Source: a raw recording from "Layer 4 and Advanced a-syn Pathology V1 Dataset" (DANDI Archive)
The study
Alpha-synuclein preformed fibrils, which seed Lewy-like aggregates, were injected into mouse primary visual cortex (V1). Neuronal calcium was then imaged in vivo, in layer 4 at 3-6 months after injection and, in another mouse line, at a later stage of pathology.

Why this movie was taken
It is one of many recordings collected to follow activity in V1, and was not chosen for what it shows. Live Scnn1a-Cre:GCaMP8s mouse 1095, 6 months after injection; the file does not say whether it got fibrils or was a control. The run is labelled DG, read as drifting gratings; stimulus times are not stored. Two-photon imaging of GCaMP8s, targeted mainly to layer 4 excitatory neurons; it brightens when they fire and does not label aggregates. Left: fluorescence, fixed contrast. Right: same field, dF/F above each pixel's 30th percentile, black 0% to white +80%; fine speckle is noise, embossed edges are tissue motion. Excerpt of 59.6 s (raw frames 27-626 of 1500, 10 Hz), 4 raw frames averaged per movie frame (0.4 s), so brief events are blurred. Frames rigidly aligned and smoothed; bleaching not corrected. Scale not recorded; the picture may be rotated or mirrored.

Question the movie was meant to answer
Which cells, if any, change in calcium signal during the run, when, and are the changes shared or independent between cells?

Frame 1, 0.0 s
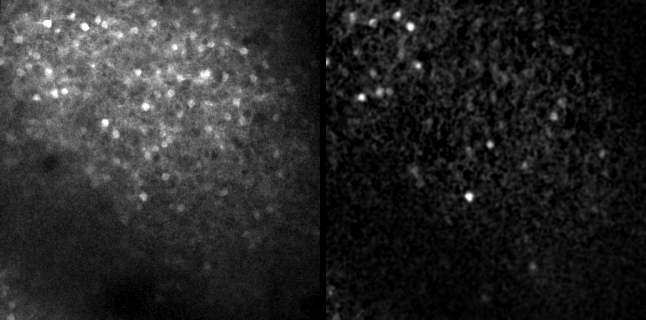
Layer 4 excitatory neurons in mouse primary visual cortex normally receive visual input from the thalamus, along with much local recurrent excitation, and pass it mainly to layer 2/3. When one of them fires, voltage-gated channels admit calcium, which binds GCaMP8s and brightens the soma; the signal outlasts the spikes, so each 0.4 s frame reports recent firing rather than single spikes. Drifting gratings should recruit different subsets according to their preferred orientation and direction. The wider study asks whether seeded alpha-synuclein aggregates alter this activity, but this mouse's treatment is unknown and aggregates are unlabelled.

Right now the population is sparsely active: roughly a dozen or so scattered somata stand above their own baseline, strongest in one isolated cell at the lower edge of the densely labelled region and in several on its opposite side, including a loose row of three neighbours. Most labelled cells are near baseline, and some of the brightest at rest show almost no dF/F, so their brightness probably reflects expression or resting calcium, not current firing. The neuropil shows no broad rise, arguing against a population-wide event. The dim region beyond the labelled cells, perhaps vessel shadow or weak expression, cannot be called silent. One frame cannot separate grating responses from spontaneous firing.

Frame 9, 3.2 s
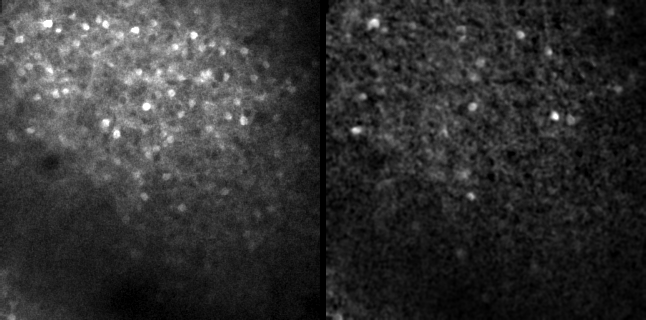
The active set turns over within about three seconds, with neurons joining and leaving at different times. The isolated lower-edge cell fades slowly but is still raised at 3.2 s; GCaMP8s usually decays faster than this after a few spikes, so its firing probably tapered off rather than stopped. A more central neuron peaks at 0.8–1.2 s and is back near baseline by 2.8–3.2 s, and the loose row of three fades by about half or more. Meanwhile a cell on the far flank of the labelled region, already weakly raised at 0 s, climbs by 0.8 s and stays high, one on the opposite side follows at about 2 s, and others join by 2.8–3.2 s.

A weak, diffuse rise also spreads through the neuropil between 2.0 and 2.8 s and persists, so a shared component now overlies the cell-specific signals. It reaches about 13% above its level at 1.6 s, while tissue structure stays equally sharp, so a focal shift is an unlikely cause. Common visual drive or arousal acting on many fine processes and out-of-focus cells could produce it. Without stimulus times, neither the turnover nor this rise can be tied to a grating.

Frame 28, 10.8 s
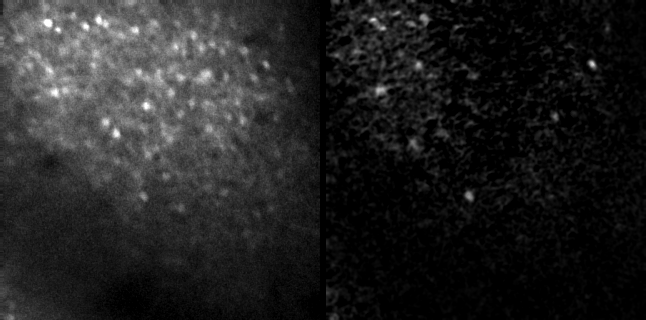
Several neurons hold a high calcium signal for many seconds while others take brief turns, so layer 4 activity stays sparse and only loosely coordinated. One upper-flank neuron strengthens by 4.4 s, stays high through 8.4 s and has largely dropped by 10.8 s; another near the upper edge is high from 4.0 to about 9 s. The far-flank cell that rose at the start outlasts both, staying raised until about 10.4 s. Such spans probably reflect repeated firing, since a single GCaMP8s transient should decay sooner, and their overlap hints at shared drive. Others do not follow: a central soma peaks at 5.2–5.6 s, an outer-flank neuron rises briefly at 6.0–6.4 s, then again from 8.4 s to a stronger peak at 9.6–10.0 s, and the isolated lower-edge cell active at 0 s is re-engaged at 10.0–10.4 s.

The neuropil rise did not simply persist; it dips at 4.4 s and recovers at 5.6 s and 9.6 s. The broad fall at 10.8 s cannot yet be read as silencing, because somata are blurred from about 9.2 s and worst at 10.4–10.8 s. The tissue probably moved, perhaps with the animal, so losses or gains in those frames may be partly focal.

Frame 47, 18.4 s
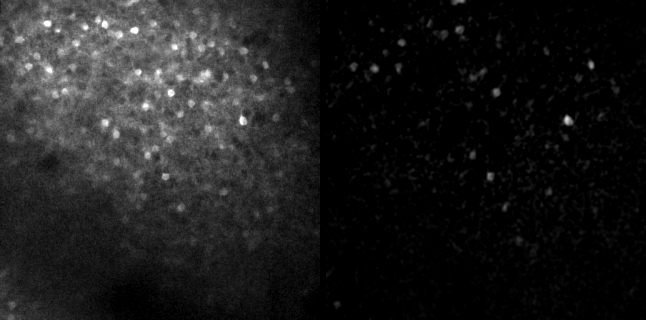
Layer 4 firing keeps passing between individual neurons, some of which are re-engaged after a pause. The outer-flank cell that peaked near 10 s falls to baseline by 12.4 s, is strongest again at 14.0–14.4 s, is near baseline at 16.0 and 17.2 s, and returns more weakly at about 18.0 s, so its bouts come roughly 4 s apart. Another cell on that flank fires at 12.4–12.8 s and decays by 13.6 s, then gives a stronger, longer response from 16.0 to 18.0 s that is decaying by 18.4 s, probably a burst or sustained train. A thin process beside this soma brightens with it, so calcium probably also rises in a proximal dendrite. On the opposite side, one soma fades after 12.0 s while a near neighbour climbs to a plateau at about 15–16.4 s, so proximity does not impose shared timing.

The neuropil rises at 13.2 s and 16.0–17.2 s, with a deep trough at 14.4–14.8 s, just when the outer-flank cell is strongest; that cell is not simply following the shared signal. Recurring drive, perhaps gratings, could explain its evenly spaced returns. Somata are sharp again by 11.2 s, which fits motion for the smear at 10.8 s, but the neuropil stays low until 12.8 s, so the shared loss itself outlasts the movement.

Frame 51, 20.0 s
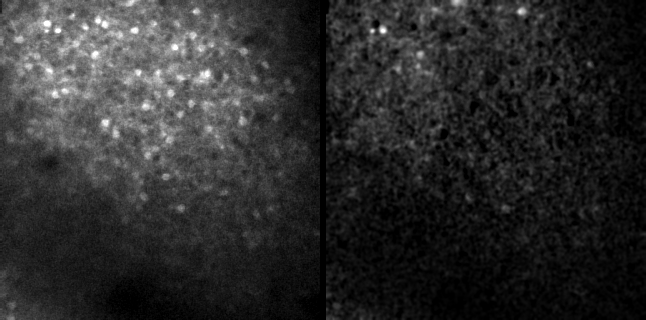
The active set changes over again, this time alongside a diffuse shared rise. The burst-like outer-flank neuron is still strong at 18.4 s, faint by 19.2 s and no longer distinct by 19.6 s, consistent with GCaMP8s decay once firing stops; its neighbour fades more slowly. A lower-central soma, raised at 18.4 s, is also lost by 19.2 s. On the opposite side of the labelled region, a soma switches on at 19.2 s and stays high. Two small adjacent somata strengthen by 20.0 s, and another appears near the upper edge.

The neuropil bottoms out at 18.8 s, then climbs steeply to 20.0 s, most on the side of these newly raised cells. Several soma-sized spots stay dark within it, so not every cell shares the rise. A visual response or arousal could explain it, but the larger frame-alignment shift from 19.6 s points to tissue movement, so part may be focal. The small pair borders a dark spot, making its gain less certain.

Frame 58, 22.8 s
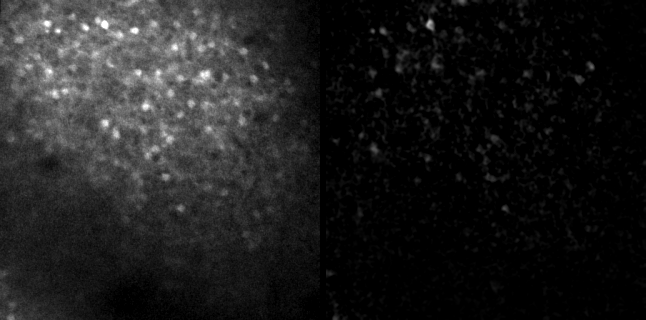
Layer 4 firing passes through another relay of neurons, then the diffuse shared signal collapses. Two adjacent somata, only weakly raised at 20.4 s, brighten together at 20.8 s; signal there lasts through 22.4 s, suggesting common input or coupling, although scatter between neighbours could exaggerate their synchrony. The upper-edge cell is largely lost by 21.6 s, as a lower central neuron flares and quickly fades. The outer-flank neuron that peaked near 10, 14 and 18 s rises again to a peak at 22.0 s, extending its roughly 4 s spacing, which favours a recurring input such as a repeated stimulus. A soma near the upper edge follows at 22.4–22.8 s, against the falling background. The brighter cell of the earlier small pair stays raised through 21.6 s, making real firing there more likely.

The neuropil eases slightly at 20.4 s, peaks at 22.0 s, then drops by 22.4 s, first on the outer-flank side, and is near baseline almost everywhere by 22.8 s. Tissue structure is unchanged during the first, largest step, so a synchronous lull after shared drive explains it better than a focal shift, since GCaMP8s decays fast. Slight softening at 22.8 s could add to the final loss.

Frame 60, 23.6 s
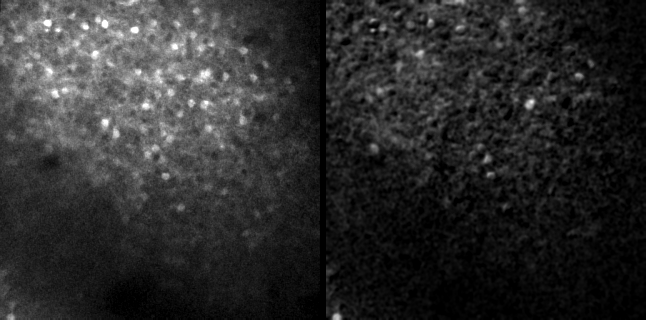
A new set of layer 4 neurons takes over as the shared signal returns, so the lull at 22.8 s was brief. One outer-flank soma, at baseline at 22.8 s, switches on by 23.2 s and stays strong at 23.6 s, brightening in raw fluorescence too while close neighbours do not follow. This is probably a burst or short train driven by input specific to that cell. A second outer-flank soma peaks at 23.2 s and is already weaker by 23.6 s. Two neighbouring lower-central somata and another near the upper flank stand out only at 23.6 s, while the upper-edge cell that led at 22.8 s decays.

The neuropil recovers by 23.2 s, first on the side opposite the outer flank, and is broader by 23.6 s. Renewed common drive could explain that, but embossed texture at 23.6 s indicates tissue movement, so a focal shift out and back remains plausible. The late, weaker somatic gains are therefore less certain than the sustained one.

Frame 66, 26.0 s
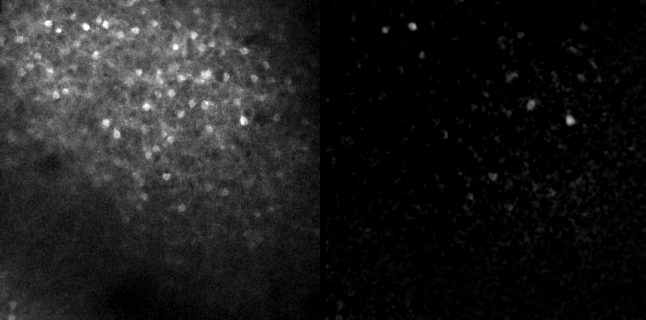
Layer 4 activity passes from the upper flank to the outer flank, and one neuron is quickly re-engaged. The outer-flank soma that was strong at 23.6 s decays to near baseline by 24.8 s, so its first burst ended. It rises again at 25.2 s and peaks at 25.6 s, about 2 s after its first peak. One return cannot separate a repeated stimulus from spontaneous firing. A second outer-flank neuron joins at 25.2 s and becomes the strongest cell at 25.6 s, clearly brighter in raw fluorescence, probably from a burst; their overlap suggests shared input.

On the upper flank, one soma peaks at 24.4–24.8 s, then fades, while another stays raised from 24.4 s onward and a close neighbour joins it around 25.2 s.

The neuropil dips at 24.8 s, partly recovers, then collapses at 26.0 s. Several active somata outlast this and the tissue stays sharp and aligned, so the shared and cell-specific signals are separable and a focal shift is unlikely. A synchronous lull is the better reading, although a blood-related contribution cannot be excluded.

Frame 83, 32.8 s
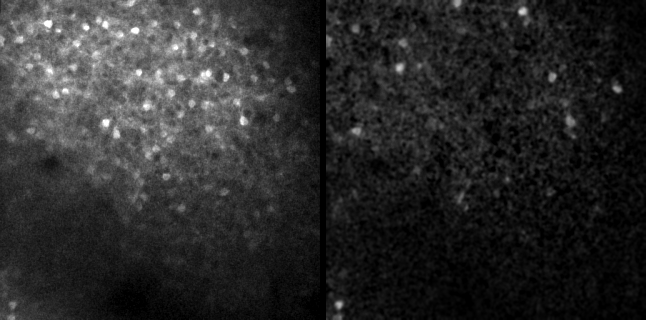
Layer 4 neurons hand over almost completely, and a few keep firing through a deep loss of the shared signal. Of the outer-flank pair strong at 26.0 s, the brighter neuron is near baseline by 26.8 s as its burst ends, while the other stays weakly raised until about 28 s. A soma beside the dim zone flashes at 27.6 s and is already falling at 28.0 s, probably a short burst. A different scatter of somata is raised at 28.4 s, then largely lost by 29.6 s. A far outer-flank neuron stands out from 30.0 s, peaks at 31.2 s and remains raised at 32.8 s, probably from repeated firing. Across the dim zone, an isolated corner soma flashes strongly at 31.2–31.6 s and is weaker by 32.8 s. An upper-flank soma strengthens over the same frames, while an upper-edge cell and one of the earlier outer-flank pair are up at 32.8 s.

The neuropil builds to 29.6 s, collapses to a minimum at 30.4–30.8 s and is broadly back by 31.6 s. The collapse reaches even the dim, sparsely labelled zone, but somatic structure stays sharp, so a focal shift is unlikely. A lull in widespread processes, with some out-of-focus light scattered into the dim zone, could explain it; blood-related dimming may contribute.

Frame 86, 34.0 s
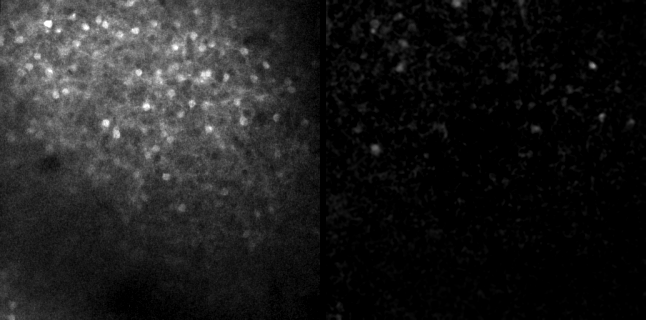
Layer 4 firing moves to a new small set of neurons as the shared signal drains away again. The cells that led at 32.8 s drop out at different rates: one of the earlier outer-flank pair is lost by 33.2 s, the far outer-flank neuron and isolated corner soma dim quickly, and the upper-flank soma declines gradually through 34.0 s. This stagger suggests that their spike trains ended or slowed independently. Another outer-flank neuron switches on by 33.2 s and stays raised to 34.0 s; it is the cell that earlier peaked every 4 s or so. A soma near the dim zone, faint at first, climbs from 33.6 s and is strongest at 34.0 s as its close neighbour fades. Both are probably firing, since their gains run against the falling background.

The neuropil weakens from 33.2 s, then falls further at 34.0 s, including over the dim zone. Tissue structure stays sharp and aligned throughout, so reduced common drive, perhaps with some blood-related dimming, is more likely than a focal change. The smaller outer-flank gains seen only at 34.0 s rest on one frame and remain uncertain.

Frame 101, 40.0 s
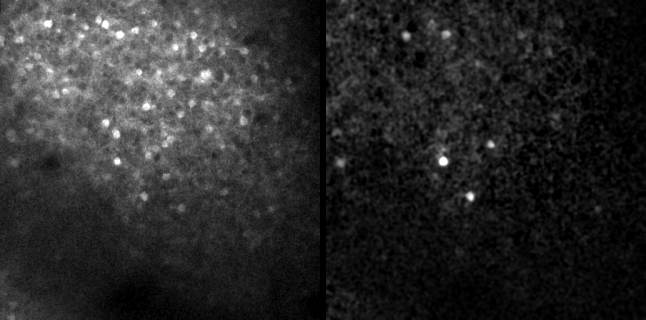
One layer 4 neuron now enters the most sustained strong activation so far. The soma, near the border with the dim zone, flashed briefly at 27.6 s but is at baseline at 34.0 s; it switches on by 35.2 s and remains intense through 40.0 s, clearly brighter in raw fluorescence too. It holds at about 90–130% above baseline for 5 s, so this probably reflects continued or repeated firing rather than one GCaMP8s transient. Prolonged preferred input or intrinsic excitability could explain it; slow calcium clearance is also possible, and nothing here links it to pathology.

Other cells keep their own timing. An outer-flank neuron is raised at 36.0–37.6 s and lost by 38.0 s. The lower soma, the same isolated lower-edge cell that led at 0 s, rises briefly at 37.2–37.6 s, dips, then climbs from 39.2 s to be strongest at 40.0 s. The central neuron that peaked near 1 s also returns at 40.0 s, so two cells of the opening set are active together again. An upper-flank cell joins by 38.8–39.6 s and holds to 40.0 s.

The neuropil rises at 36.8 s, collapses at 38.0 s and returns broadly by 40.0 s. The sustained cell stays bright and sharp throughout, so it is not following the shared signal.

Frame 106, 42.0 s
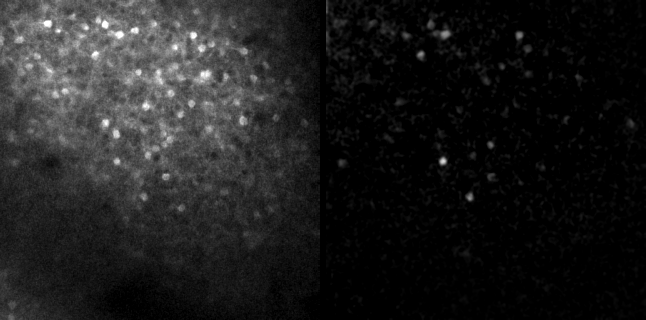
The long activation near the dim zone now winds down, probably because that neuron's firing is tapering. Its signal falls from about 115% above baseline at 40.0 s to about 55% at 42.0 s. The lower soma and the more central one also decline after 40.4 s. Overlapping declines in these three could mean a shared input is ending, although their onsets differed. Slow calcium clearance still cannot be excluded.

Upper-flank cells join at separate times. One near the upper edge switches on by 40.4 s and holds, only slightly weaker by 42.0 s, with a weaker rise in its neighbour; it is the upper-edge cell that was active for several seconds early on. Another appears at 41.6 s and strengthens at 42.0 s against the falling background, so it is probably firing.

The neuropil signal is broadly up at 41.6 s, then drops about 12% within one frame, including over the dim zone, while somata stay sharp and in place. A focal change is therefore unlikely. The loss is not too fast for the sensor, which halves in about 0.2 s after input ends in fly visual neurons (PMC10060165), so an abrupt end of shared input is possible; blood-related dimming may contribute and slightly exaggerate the final somatic declines.

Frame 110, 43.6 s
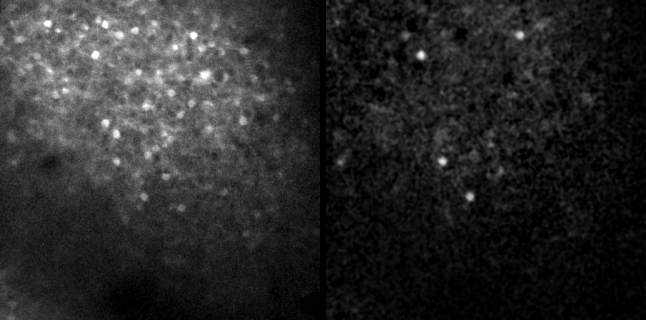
The long-active neuron near the dim zone has not shut off: its decline halts at 42.4–42.8 s and it recovers slightly by 43.2–43.6 s, to about half its earlier height, suggesting continued but weaker firing. The lower soma nearly disappears at 42.4 s and returns by 43.6 s. Its dip is deeper than that of the surrounding neuropil, so its firing probably paused with, or was driven by, the same shared input.

An upper-flank neuron makes the clearest case for fresh recruitment: it strengthens by 42.8 s, before the background recovers, and stays strong, probably from repeated firing. Its upper-edge neighbour instead fades out by 43.6 s, against the rising background, while the other upper-edge cell dips at 42.4 s and strengthens again by 43.6 s. An outer-flank neuron flashes at 42.4 s, when shared signal is minimal, then decays over about a second, consistent with a short burst.

The neuropil stays near baseline until 43.2 s, then rises broadly at 43.6 s. Structure stays aligned across that rise, and the softer contrast of somata fits brighter neuropil around them, so common drive is more likely than a focal shift.

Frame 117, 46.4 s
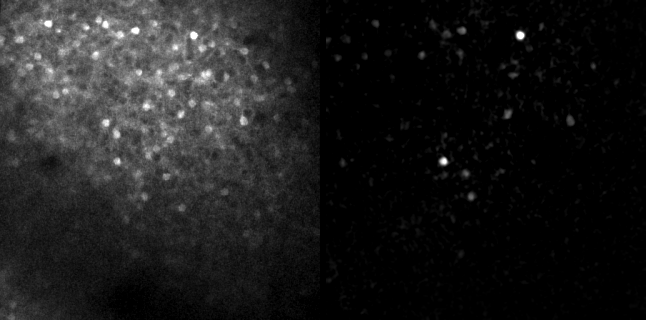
Two layer 4 neurons strengthen again while a third winds down, so individual cells keep separate firing schedules. The upper-flank neuron recruited by 42.8 s stays strong through 44.4 s, then is only faint by 45.6 s, probably because its spike train slowed or ended. The soma near the upper edge does the opposite: it weakens at 44.4–44.8 s, then is intense from 45.2 to 46.4 s, brighter in raw fluorescence too.

The neuron near the dim zone stays low from 44.0 to 45.6 s and then doubles to a new peak at 46.4 s, below its earlier maximum but against a falling background. Its long activation is therefore better read as repeated bouts of firing than as slow calcium clearance. The lower soma instead peaks again at 44.8–45.6 s and then fades, so their earlier parallel declines did not reflect a lasting shared drive. A central soma builds gradually from 44.4 to 46.0 s.

The neuropil signal is broad at 44.8–45.6 s and collapses by 46.4 s, including over the dim zone. Tissue structure is unchanged, so reduced common drive is more likely than a focal shift, although blood-related dimming may contribute.

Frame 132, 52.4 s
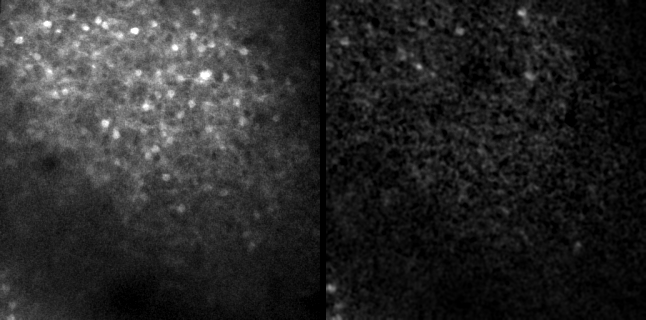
Layer 4's strongest neurons fall quiet one after another, and no equally strong set replaces them. The neuron near the dim zone is still intense at 47.2 s, much weaker at 48.4 s, faint at 49.6 s and near baseline by 50.4 s, dimming in raw fluorescence too, so its roughly 14 s of repeated bouts has probably ended. The upper-edge soma stays strong through 48.4 s and is largely lost by 49.6 s. An outer-flank neuron instead peaks at 46.8 s and has more than halved by 47.6 s, like a shorter burst. Their different timing favours separate spike trains ending over one common shut-off.

What remains is modest: an upper-flank soma is raised from 49.6 s and still weakly so at 52.4 s, when a few scattered somata also appear. Corner-cell gains from 51.2 s are uncertain because embossed texture then indicates tissue movement.

The neuropil is broadly up at 47.2 s, lost mainly on the upper flank at 48.4 s, and broad again at 52.4 s without strong somata. Distributed weak input could explain that return, but so could a focal shift.

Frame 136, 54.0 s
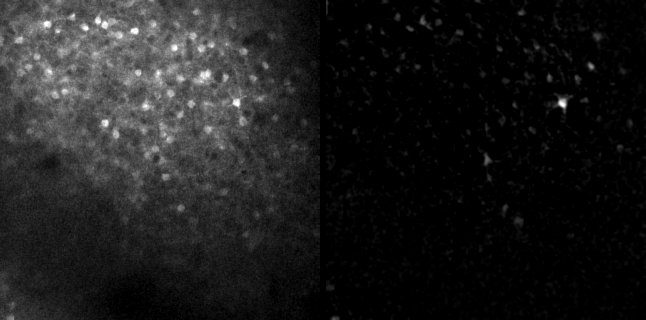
One outer-flank neuron breaks the quiet spell, probably with a strong burst or sustained train. Its soma is near baseline at 52.4 s, switches on by 53.2 s and is intense by 53.6–54.0 s, brighter in raw fluorescence too. Short processes stand out around it, consistent with calcium also rising in its proximal dendrites. The neuron holds its signal as the background falls, so it is not following the shared component, and close neighbours show only weak gains.

A lower-central pair of small bright patches appears at 53.2 s and fades through 54.0 s. This could be a brief response, but tissue texture at 52.8 s and altered sharpness afterward suggest a change of plane, and the larger patch borders a dark spot, so firing there is less certain. The corner cells, raised through 52.8 s, fade by 54.0 s.

The neuropil signal lasts through 53.6 s, then drops about 10% within one frame almost everywhere. Shared input ending could produce this, but here the tissue is also moving, so part of the loss may be focal.

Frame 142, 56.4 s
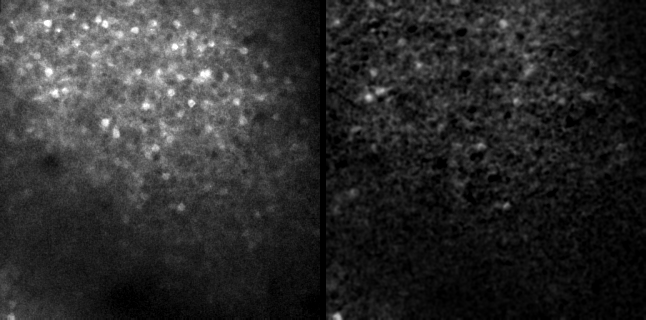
Layer 4 activity passes from one outer-flank neuron to cells on the upper flank as a diffuse signal rebuilds. The outer-flank neuron's process signal is gone by 54.4 s, but its soma holds most of its height until 55.6 s and only then drops to near baseline by 56.4 s. That plateau is too long for calcium clearing after one burst, so it probably kept firing at a lower rate for over a second. Its final fall runs against a rising background.

An upper-flank soma switches on at 54.8 s, before shared signal reaches its side, then holds for about a second and weakens, favouring its own short spike train. Two adjacent somata nearby brighten together by 56.4 s, in raw fluorescence too, suggesting common input, though one frame cannot establish it. The isolated corner soma strengthens from 55.6 s.

The neuropil is lowest at 54.4 s, recovers first on the outer-flank side and builds over about 2 s. That graded rise fits growing distributed input, but embossed texture and dark soma-sized spots leave a slow focal shift possible.

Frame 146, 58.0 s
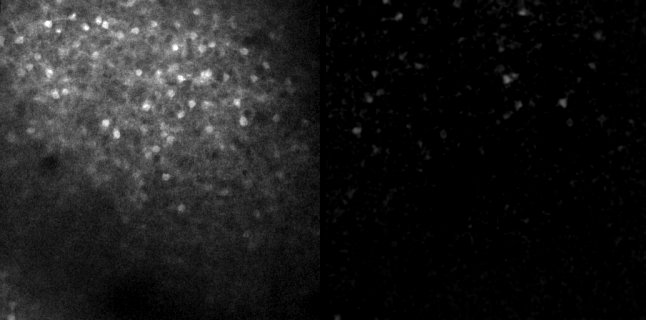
Layer 4 firing passes back from the upper flank to the outer flank as the diffuse signal drains away. The upper-flank pair that brightened together at 56.4 s separates by 56.8 s: one soma stays strong while its neighbour is already weaker, and both are modest by 57.2 s. Any shared input was therefore brief, or one cell fired longer. The isolated corner soma is also largely lost by 56.8 s.

On the outer-flank side, a soma switches on at 57.2 s, peaks at 57.6 s and remains raised at 58.0 s, probably from a short burst. It brightens in raw fluorescence too and survives the background loss, although its elongated signal could include an adjacent cell or process. A close neighbour holds a weaker rise. Farther out, one soma flashes for a single frame at 57.6 s, while the neuron that burst at 53.2–54.0 s is moderately raised again from 57.2 s and holds through 58.0 s, so it has probably resumed firing.

The neuropil weakens from 56.8 s, then nearly vanishes at 58.0 s, including over the dim zone. Somata are sharp and aligned in that last frame, so waning shared input could explain the whole decline, though blood-related dimming may contribute.

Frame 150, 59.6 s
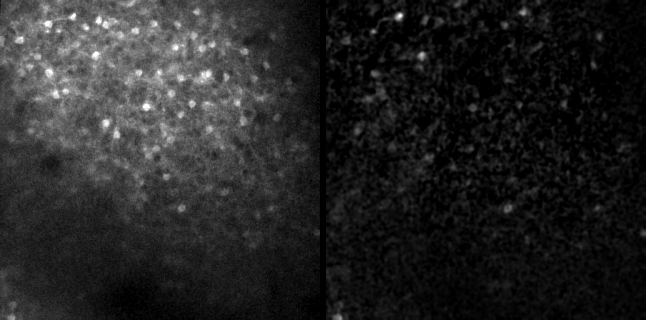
Layer 4 firing passes back to upper-flank neurons as the outer-flank cells wind down. The outer-flank soma that peaked at 57.6 s is near baseline by 58.8 s, consistent with calcium clearing after a short spike train, while a close neighbour briefly strengthens at 58.8 s and the neuron farther out stays raised until then, both weakening by 59.2 s. One upper-flank soma, the neuron recruited around 42 s, rises by 58.8 s and holds through 59.6 s, bright in raw fluorescence too. It stays strong through the background trough at 59.2 s, so it is probably firing independently of the shared signal. A soma at the upper edge rises at 58.8 s, dips, then is strongest at 59.6 s, with a thin process also raised; calcium may be rising in a neurite.

The neuropil stays low until 59.2 s, then returns weakly and broadly at 59.6 s, even over the dim zone. A lower-edge soma, not the one active at 0 s, and the isolated corner soma rise in that same frame, so shared drive could explain them. To the end, staggered single-cell activity outlasts swings in shared signal.

